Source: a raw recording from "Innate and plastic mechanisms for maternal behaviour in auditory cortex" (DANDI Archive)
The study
Mouse pups away from the nest emit ultrasonic distress calls, and virgin females can learn to retrieve them while co-housed with a mother and litter. The authors image calcium in excitatory or inhibitory neurons of female auditory cortex during tones, pup calls and tempo-morphed calls, asking how much call sensitivity is innate and how experience and oxytocin shape it.

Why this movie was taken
It is one of many recordings comparing cell types, sounds and maternal experience; nobody chose it for what it shows, so it may be uneventful. Mouse EV105 (C57BL/6 listed), a co-housed virgin, left auditory cortex in vivo. Single grey panel, two-photon; a calcium indicator (not named) in inhibitory neurons, brighter as calcium rises with firing. Prototypical calls (most common interval between syllables) and non-prototypical calls were played; the file name suggests one non-prototypical (j1a) and two prototypical (j6a, j6b). Sound times are not stored, so changes cannot be tied to a call. Excerpt of raw frames 598-831 of 1220, 3.9 frames per s, 0 to 59.14 s of clip time. Running mean of 3 frames (0.8 s), light smoothing, fixed contrast, gamma 0.7; no motion or bleaching correction. Scale not recorded; the picture may be rotated or mirrored.

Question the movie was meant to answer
Do inhibitory neurons in an experienced female's auditory cortex change their calcium signal during pup calls, and does this differ between call types?

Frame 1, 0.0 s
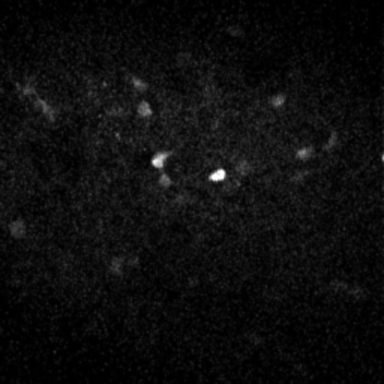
The inhibitory neurons of this co-housed virgin's left auditory cortex are the only cells carrying the calcium indicator, so a dozen or so somata and a few stretches of process stand out from dark tissue that must also hold many unlabelled excitatory neurons. That sparseness fits cortex generally, where GABA-releasing cells are roughly a fifth or less of neurons. When such a cell fires, calcium enters through voltage-gated channels and the indicator brightens within a fraction of a second, then fades more slowly as calcium is pumped out. Its GABA restrains neighbouring excitatory cells and sharpens their timing, which matters for calls defined by the interval between syllables. In other work, maternal experience and oxytocin shift this balance of excitation and inhibition; the recording asks whether the inhibitory side follows call tempo.

At this moment the cells differ widely. One compact soma is bright enough to saturate, a neighbour with a tapering process, probably a proximal dendrite, is intermediate, and the cell just beside that one is dim, like most others. The brightest may be firing, but strong indicator expression, high resting calcium or better focus would look the same. One frame cannot separate these; only changes over time will.

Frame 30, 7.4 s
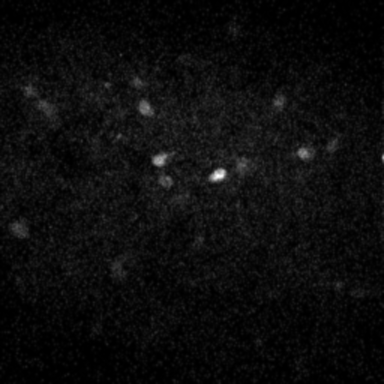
The inhibitory cells show no clear firing response here, but their signal is not flat. The brightest soma loses about a fifth of its light in the first 1.5 s and then levels off. That could be the tail of calcium falling after earlier firing, or a small loss of focus. The tapering neuron dips several times and recovers within a second or so. Strong expression, high resting calcium or sustained firing still best explains why the brightest cell stays so bright.

The tapering neuron then drops by nearly half by 7.4-7.7 s. Falling calcium after reduced firing could do this, but several cells change outline at the same moment. The dim neighbour now shows a darker centre, probably its nucleus, from which many calcium indicators are largely excluded. The long process near the edge of the field breaks up, and the faint soma beside the brightest cell becomes a little clearer. Brain movement, from breathing or a body movement, has probably carried the tissue slightly through the focal plane. The dimming therefore cannot be read as inhibition switching off.

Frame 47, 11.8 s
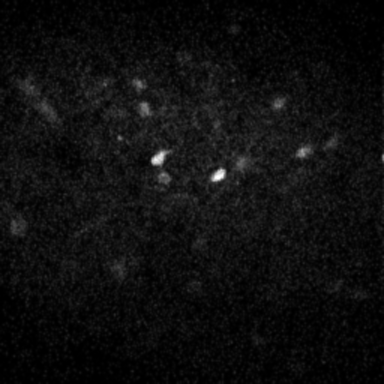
The fine inhibitory dendrites and axons that make up part of the neuropil give the first hint of shared activity: the haze between somata brightens by roughly a fifth from about 10.3 to 11.8 s. Calcium entering many thin processes at once would look like this. The rise is spread across the field, which a sideways shift would not produce, although some depth change is possible.

The somata show no burst to match it. The tapering neuron regains its brightness by 8.2 s, dips again near 9 and 10.5 s, and is bright at 11.8 s; a burst should give a quick rise and a smooth decay, and this course does not. At 11.8 s the long process near the edge of the field is continuous again. The tapering neuron and its dim neighbour have shifted slightly one way and a soma farther off slightly the other, while the brightest cell stays in place. Firing does not displace somata, so the brain is probably still moving while each frame is scanned line by line.

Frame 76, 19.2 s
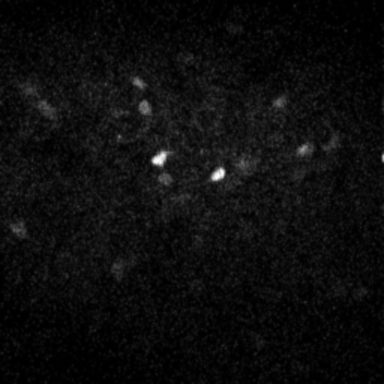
The inhibitory neurons show no distinct calcium transient over these seven seconds, and the haze of fine processes sinks back to its earlier level by about 15 s. The tapering neuron does not hold steady: it dims by about a fifth near 13.5 s, recovers, and is about a fifth above its early level from 16 to 19 s. Slow recruitment of firing could raise it, but the repeated dips fit small shifts in depth as well. Because both bright somata are close to or at the top of the display range, modest firing changes in them could be hidden, so the brightest cell's apparent steadiness is only weak evidence against activity.

The dimmer cells, which have room to brighten, show no lasting rise here. One soma of the pair above the tapering neuron becomes rounder and more sharply outlined by 19.2 s, while the long process near the edge fades into pieces again. Such opposite changes without a burst probably reflect small shifts in depth. Any response to calls here is absent, weak or too brief to stand out.

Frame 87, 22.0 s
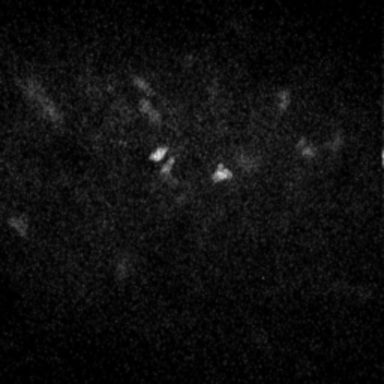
The inhibitory cells stay steady until about 21.0 s, with no calcium transient; then the brain moves abruptly, probably because the mouse shifts its body. By 21.5 s the tapering neuron has broadened and the brightest cell has become three-lobed. By 22.0 s a second elongated piece lies beside the tapering neuron, and the pair above it is drawn out in a similar direction. Living somata cannot split or sprout within half a second, so these are probably the same cells caught at different positions and blended by the three-frame average.

The brightest cell's dimming therefore need not mean reduced firing: its light is spread over a larger area, and part of it may have left the focal plane. The fragment beside the tapering neuron is likewise not evidence of a newly active cell. This is the strongest support so far for the motion proposed earlier. In other work, body movement and arousal change the firing of cortical inhibitory neurons, but any such change would be hidden here.

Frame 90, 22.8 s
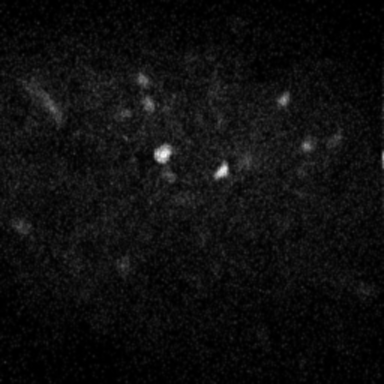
The tissue is still displaced, by more than half the width of the brightest soma, but for a moment it moves slowly enough for the inhibitory neurons to be drawn as single somata again. The piece beside the tapering neuron merges with it by 22.3 s and is gone by 22.8 s, leaving one round soma with its dim neighbour faint below. Over the same interval the brightest cell loses its lobes and becomes a compact wedge, and the drawn-out pair separates into two rounded somata. Recovery this quick and this widespread supports the reading that displaced views of the same cells had been blended.

The tapering neuron now looks rounder and fuller than before the movement, and a faint soma beside the pair has become clearer. With the brain held away from its starting position, some cells are probably cut through a wider part. Movement-related firing could also have raised calcium, and the haze between somata is about a tenth above its earlier level, but sharpening and reshaping across several cells fit motion better.

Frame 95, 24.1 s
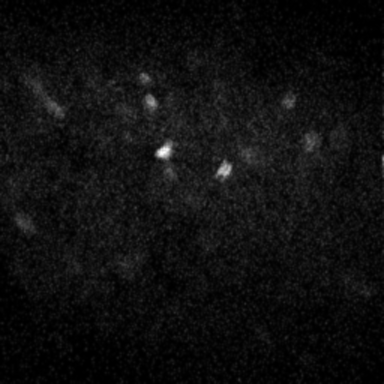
The brain keeps moving away from its starting position, and the inhibitory neurons are resampled at changing depths. The tapering neuron stays broad until 23.3 s, becomes ragged at 23.6 s and by 24.1 s is a small wedge with a core still bright. A decaying calcium signal should dim the soma while leaving its outline largely intact, so this shrinkage fits a different slice through the cell better. The brightest cell meanwhile dims and becomes notched, probably from movement during scanning, and most somata shift the same way.

The lower soma of the pair grows brighter and more sharply outlined, while the soma far across the field dims and the faint one beside the pair disappears. These opposite changes favour tilt or depth drift over a shared change in firing. The haze of fine processes does the one thing that motion explains less easily: it climbs across the field, to nearly a quarter above its level before the movement. Inhibitory dendrites and axons may be taking up calcium as the animal moves.

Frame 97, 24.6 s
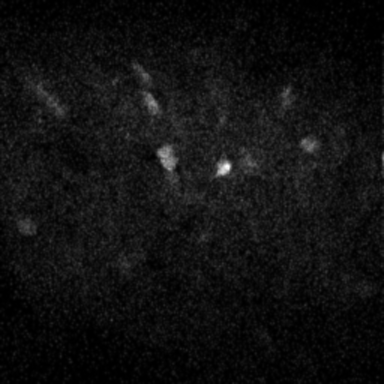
Activity is probably spreading through the fine inhibitory processes while the brain is still displaced: in half a second the haze between somata rises from about a quarter to about two fifths above its level before the movement. The rise reaches all parts of the field, though to different extents. Calcium entry into many dendrites and axons at once would do this, and in other work body movement and arousal alter the firing of auditory cortical inhibitory neurons (PMC10216262). A change of depth could add to it.

The somata cannot be read so easily. The tapering neuron gains a second lobe on the side facing its dim neighbour at 24.3 s, and by 24.6 s the two form one broad, dimmer profile. Half a second is too fast for a soma to grow, so this is probably a blend of displaced views, and its dimming need not mean less firing. The brightest cell does the reverse, regaining a compact core with a short extension, probably the base of a dendrite. A depth shift or uneven tissue movement would explain the contrast.

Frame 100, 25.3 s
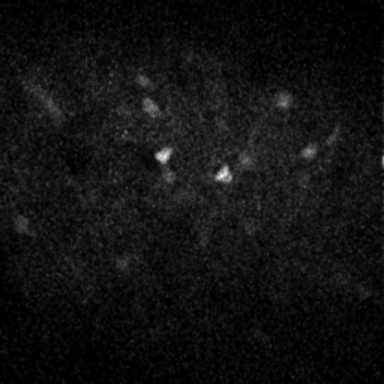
The haze of inhibitory processes keeps brightening, to more than half above its level before the movement, as the brain passes its greatest displacement near 24.8 s and starts back. The haze grows while the somata are still being reshaped, so the calcium rise in fine processes probably began during the movement rather than after it.

The somata separate into distinct cells again. The tapering neuron pulls apart from its dim neighbour by 25.1 s and is a compact, bright wedge at 25.3 s, which supports reading their merger as a blend of displaced views. The brightest cell shows the step itself: it is two-lobed at 24.8 s, then a single, somewhat dimmer triangle displaced toward where the second lobe lay. The drawn-out pair becomes two shorter somata, and most cells shift in that same direction. Farther across the field one soma becomes rounder and clearer. A thin process, probably a dendrite, appears beside another by 25.1 s; dendrites do not grow this fast, so the focal plane has probably changed too.

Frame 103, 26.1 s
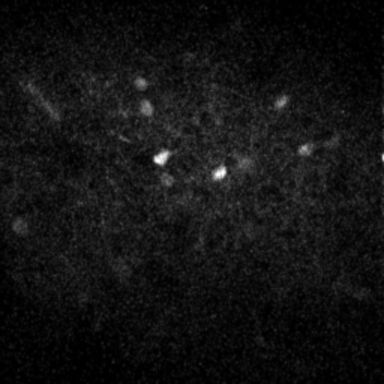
The brain is returning to its starting position, and the inhibitory neuropil is now at its brightest so far, about 70% above its level before the movement. The haze outlasts most of the displacement, so blur cannot explain it, and calcium entering many dendrites and axons probably does. A tone recording from the same field of this mouse shows a similar haze rise with a similar jolt, so calls are not needed to explain it.

The somata become compact and distinct again. The brightest cell collapses from a triangle to a small oval by 25.6 s, and the tapering neuron recovers its taper and a brighter core by 26.1 s. The faint soma beside the brightest cell brightens by more than a third over its early level, even above its own raised surroundings, and the soma far across the field gains about half. A shared rise in firing, as arousal after movement could cause, now explains more than refocusing alone. The long process near the edge sharpens into a thin, continuous line, so some refocusing contributes as well.

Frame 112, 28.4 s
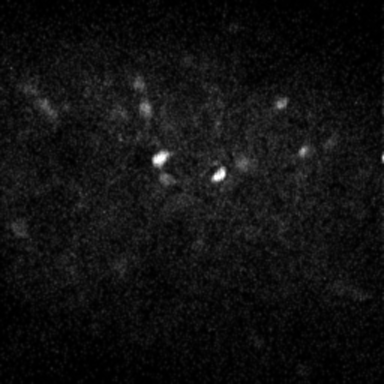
The shared calcium rise in the fine inhibitory processes peaks at about 26.5 s and starts to fade, while several somata reach a higher level than before the movement. The haze drops from about 70% to about 45% above its earlier level. The tapering neuron climbs by roughly a quarter from 26.1 to 27.4 s, and the dim neighbour brightens by half and largely falls back by 28.4 s. The soma far across the field and the faint one beside the pair, both unsaturated, stay well above their early brightness. The brightest cell hardly changes.

The brain is calmer but not fixed, so part of this may be a new focal position. The tapering neuron loses most of its taper by 28.2 s, its neighbour lengthens into a wedge, and the long process near the edge breaks up and thickens. Yet a loss or gain of focus should not brighten the haze everywhere and then let it decay over two seconds. Movement-linked firing followed by partial calcium clearance fits better, with some cells joining and others not.

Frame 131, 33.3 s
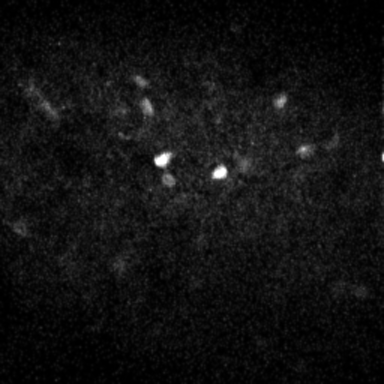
The dim neighbour of the tapering neuron gives the clearest candidate for a calcium transient so far. Between 29.7 and 30.7 s its soma rises from about 1.2 to about 2.0 times its level before the movement, then starts to decline, reaching about 1.9 by 33.3 s. Its outline hardly changes, which suits calcium entry better than a new slice. The brightest cell steps up by about a third in the same second and fills out; saturation means this is an underestimate. Some two seconds later the haze of fine processes makes a second, smaller peak, and the soma far across the field brightens to about twice its early level. This is probably a shared bout of firing in part of the inhibitory network.

A small shift of the tissue occurs at 30.0 s, so a depth change may contribute to the step. The big displacement is over, however, and cells elsewhere do not all follow: the somata nearer the edges gain little. Sound times are not stored, so a pup call, arousal or spontaneous activity could each be the trigger. By 33.3 s the neighbour is again a compact ring around a darker centre, probably its nucleus.

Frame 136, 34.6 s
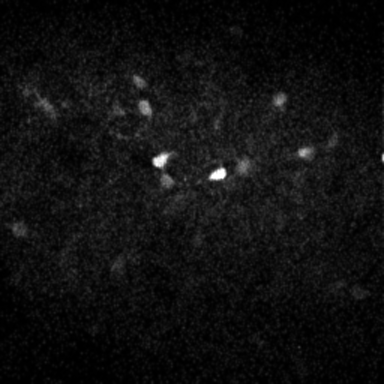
The shared calcium signal is fading: the haze of inhibitory processes falls from about half to about a third above its early level, and the dim neighbour declines from about 1.85 to about 1.6 times its own. Decay in both soma and neuropil is what clearance of calcium, as firing slackens, should look like. The brightest cell and the lower soma of the pair remain raised.

Small depth changes ride on top of this. The brightest cell stretches from a rounded soma into a wedge by 34.1 s. At 34.6 s a faint, beaded line continues from its narrow end toward the dim neighbour, probably a dendrite entering the focal plane. The tapering neuron's process likewise becomes longer and curved while its soma dims slightly, as expected if the slice now passes nearer the base of that dendrite. The dim neighbour loses its dark centre and becomes a filled, angular profile, so the slice has probably moved toward one side of the soma. The faint soma beside the brightest cell becomes clearer and more compact, more likely from focus than from calcium.

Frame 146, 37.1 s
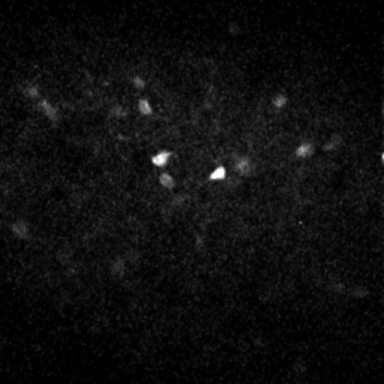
The shared signal in the fine inhibitory processes runs down almost to its starting level by 37.1 s, while the somata follow more unevenly. The dim neighbour is still about 1.8 times its early brightness near 36.5 s after a small rebound, so calcium in that soma outlasts the haze. Indicator decay after one brief burst should be quicker than this, so the cell has probably kept firing at a falling rate.

The tapering neuron brightens from 35.1 to 35.8 s, stays intense until 36.6 s, then becomes dimmer and mottled at 37.1 s. A short burst could produce that rise and fall, but its neighbours argue for a depth shift. The faint soma beside the brightest cell does the reverse, fading as the tapering neuron brightens and returning at 37.1 s. The soma across the field is blurred at 35.1 s and sharper by 35.8 s, and the brightest cell changes from a blunt oval to a pointed wedge. The beaded line, probably a dendrite, is gone by 35.1 s, so it was in focus only briefly.

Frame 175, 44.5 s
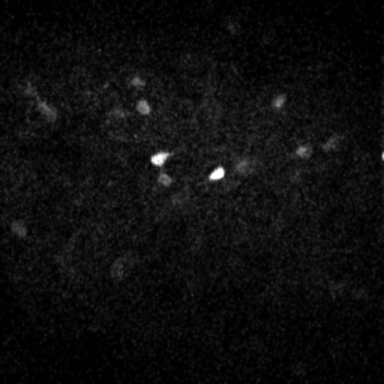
The dim neighbour's calcium signal goes on declining, from about 1.7 to about 1.4 times its early level, while the inhibitory neuropil has returned to baseline. This slow return continues the decay of the last several seconds and fits firing that tapers off. The two bright somata also stay above their early level, although a lasting change of focus would do the same.

Two brief depth shifts interrupt the decline. At about 41.6 s the tapering neuron and the brightest cell both dim by a quarter or more and the far soma fades, while the faint soma beside the brightest cell brightens for under a second. Opposite changes in neighbours fit movement through the focal plane better than a pause in firing. At about 43.2 s the tapering neuron narrows and dims and the lower soma of the pair is drawn out, but the brightest cell becomes blunt and brighter rather than dimmer. All are compact again by 44.5 s. The dim neighbour then shows a ring around a darker centre, consistent with its nucleus, and a thin strand spans the gap to the tapering neuron, probably a dendrite of one of them; it does not establish a synapse.

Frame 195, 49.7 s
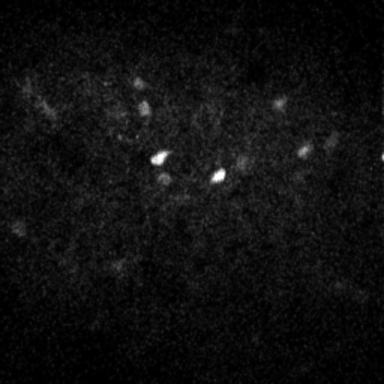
The dim neighbour completes its return, to within about 15% of its early level by 47 s, so its rise lasted some sixteen seconds in all. Calcium clearance as firing wanes explains that smooth course better than a fixed new focal depth.

Brief depth shifts continue. The tapering neuron is mottled at 45.3 s, a solid wedge at 47.1 s, dim near 48.3 s, mottled at 48.9 s and sharply tapered at 49.7 s. The brightest cell goes from a triangle to an oval, then ends slightly narrower. The neighbour keeps a dark centre at 47.1 s, but by 49.7 s its ring is open on one side, as if the slice grazes the nucleus unevenly. The lower soma of the pair also shows a darker interior, so nuclear exclusion probably applies to more than one cell.

From 48.6 s the haze of fine processes rises again, by about a quarter to 49.7 s, with a few bright specks near the pair. It is spread across the field, so a new, smaller wave of calcium in inhibitory dendrites and axons is likely, although depth change may contribute.

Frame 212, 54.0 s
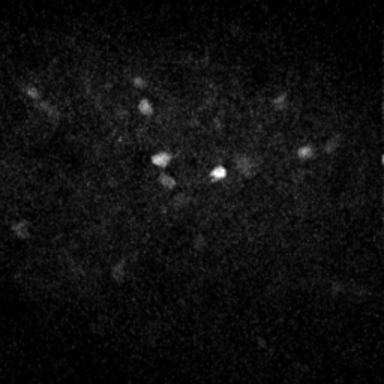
The inhibitory neuropil completes two small waves: the haze peaks about 30% above baseline at 50.2 s, sinks by 51.7 s, and peaks again at about 25% near 53.3 s. Calcium in many fine dendrites and axons would rise and fade this way. The dim neighbour also brightens to about 1.5 times its early level near 52 s, but this is brief and within reach of a focus change.

Small brain shifts occur near both waves, so movement and activity may again be linked. At 50.4 s both bright somata broaden and the tapering neuron dims, yet both are compact and bright by 51.2 s and hold until 53.3 s, while the neighbour keeps its ring around a darker centre. By 54.0 s the tapering neuron is broader, dimmer and nearly without its taper, and its neighbour becomes a filled oval displaced one way while the brightest cell moves the other. One soma across the field thins to a streak as a compact spot emerges along the long process near the edge. Reduced firing could dim a cell but not reshape and displace its neighbours, so a new shift in depth, probably uneven, is likelier.

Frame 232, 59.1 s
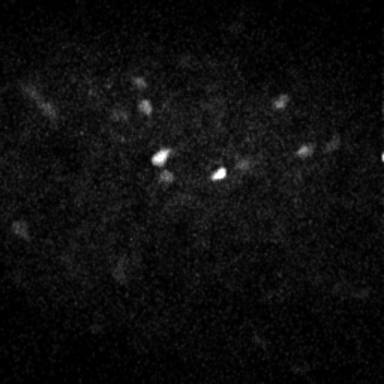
The inhibitory network ends the clip quietly: the neuropil haze drifts back to within a few percent of its early level by about 55.6 s, and no new shared rise follows. The brain recovers from its last shift by 54.8 s. The tapering neuron regains its taper and intensity, the brightest cell becomes a compact wedge, and the dim neighbour shrinks to a rounder profile. The soma that had thinned to a streak fills out, and the compact spot on the long process fades. This joint return supports a brief depth shift at 54.0 s rather than reduced firing.

Several cells nonetheless finish above where they began. Compared with their level before the large movement, the tapering neuron is about 40% brighter, the brightest cell about 20%, the lower soma of the pair about 20% and the unsaturated soma far across the field about 50%. Continued firing could hold calcium up, but a slightly changed focal depth would do so too, because the haze has returned and other somata have not gained. Without sound times or motion correction, this minute cannot show whether these cells respond to calls or distinguish their tempo.

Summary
Inhibitory neurons of auditory cortex release GABA, restraining neighbouring cells and sharpening their timing. Firing opens voltage-gated calcium channels, so active somata and fine processes should brighten and then fade. For 21 s this population showed little beyond small depth shifts and one weak rise in the neuropil near 12 s. From 21 to 26 s the brain was displaced by up to most of a soma's width, probably as the mouse moved; somata appeared lobed, doubled or merged.

During this movement the inhibitory neuropil brightened across the field, to about 70% above its earlier level at 26.5 s, as the brain settled. At 30-31 s the dim neighbour of the tapering neuron rose to twice its early level and the brightest cell stepped up by a third. The haze and the soma far across the field peaked again at 32-34 s. The haze was back near baseline by about 37 s and the dim neighbour by about 47 s. Smaller neuropil waves came at 50 and 53 s. Several other somata did not join, and brief depth shifts continued throughout.

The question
Only in part. Inhibitory neurons probably did change their calcium signal, most clearly in the neuropil at 24-28 s and in the dim neighbour from 30 to 47 s. A depth shift does not easily explain a field-wide rise and fall, or a soma that doubles within a second and decays smoothly with its outline kept. Neither can be assigned to a prototypical or non-prototypical call, because sound times are missing. The first wave accompanies movement, and a tone recording from the same field of this mouse shows a similar neuropil rise with a similar jolt, so movement or arousal is a sufficient explanation for it. The clip therefore says nothing about call tempo. Saturation hides part of the change in the two brightest cells, and averaging and motion could hide weak responses elsewhere.

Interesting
1. The neuropil brightens while the brain is displaced and stays bright for over ten seconds. Movement-linked arousal may recruit inhibitory dendrites and axons; in other work auditory cortical neurons, including somatostatin cells, are raised or lowered at running onset (PMC10216262). Moderate confidence in a calcium rise, low in its cause. Pure tones can themselves trigger whisker and body twitches (PMC13326863), so a call might start the chain. Test with synchronised sound times, body and pupil video, and silent trials.

2. The dim neighbour's rise at 30 s lasts about sixteen seconds, long for one brief burst, and follows the movement by several seconds. It may have fired at a slowly falling rate, alone or with the brightest cell. Moderate confidence, because a small tissue shift coincides with the onset. Test with a calcium-independent second fluorophore and electrical recording.

3. The two bright somata show no clear dark centre, whereas the dim neighbour does (33.3, 44.5 s). Indicator filling the nucleus, which long or strong expression can cause and which blunts responses (PMC9699699), might explain this, or high resting calcium in a particular subtype. Low confidence, because saturation could hide a nucleus. Test with lower laser power, depth stacks and subtype staining.

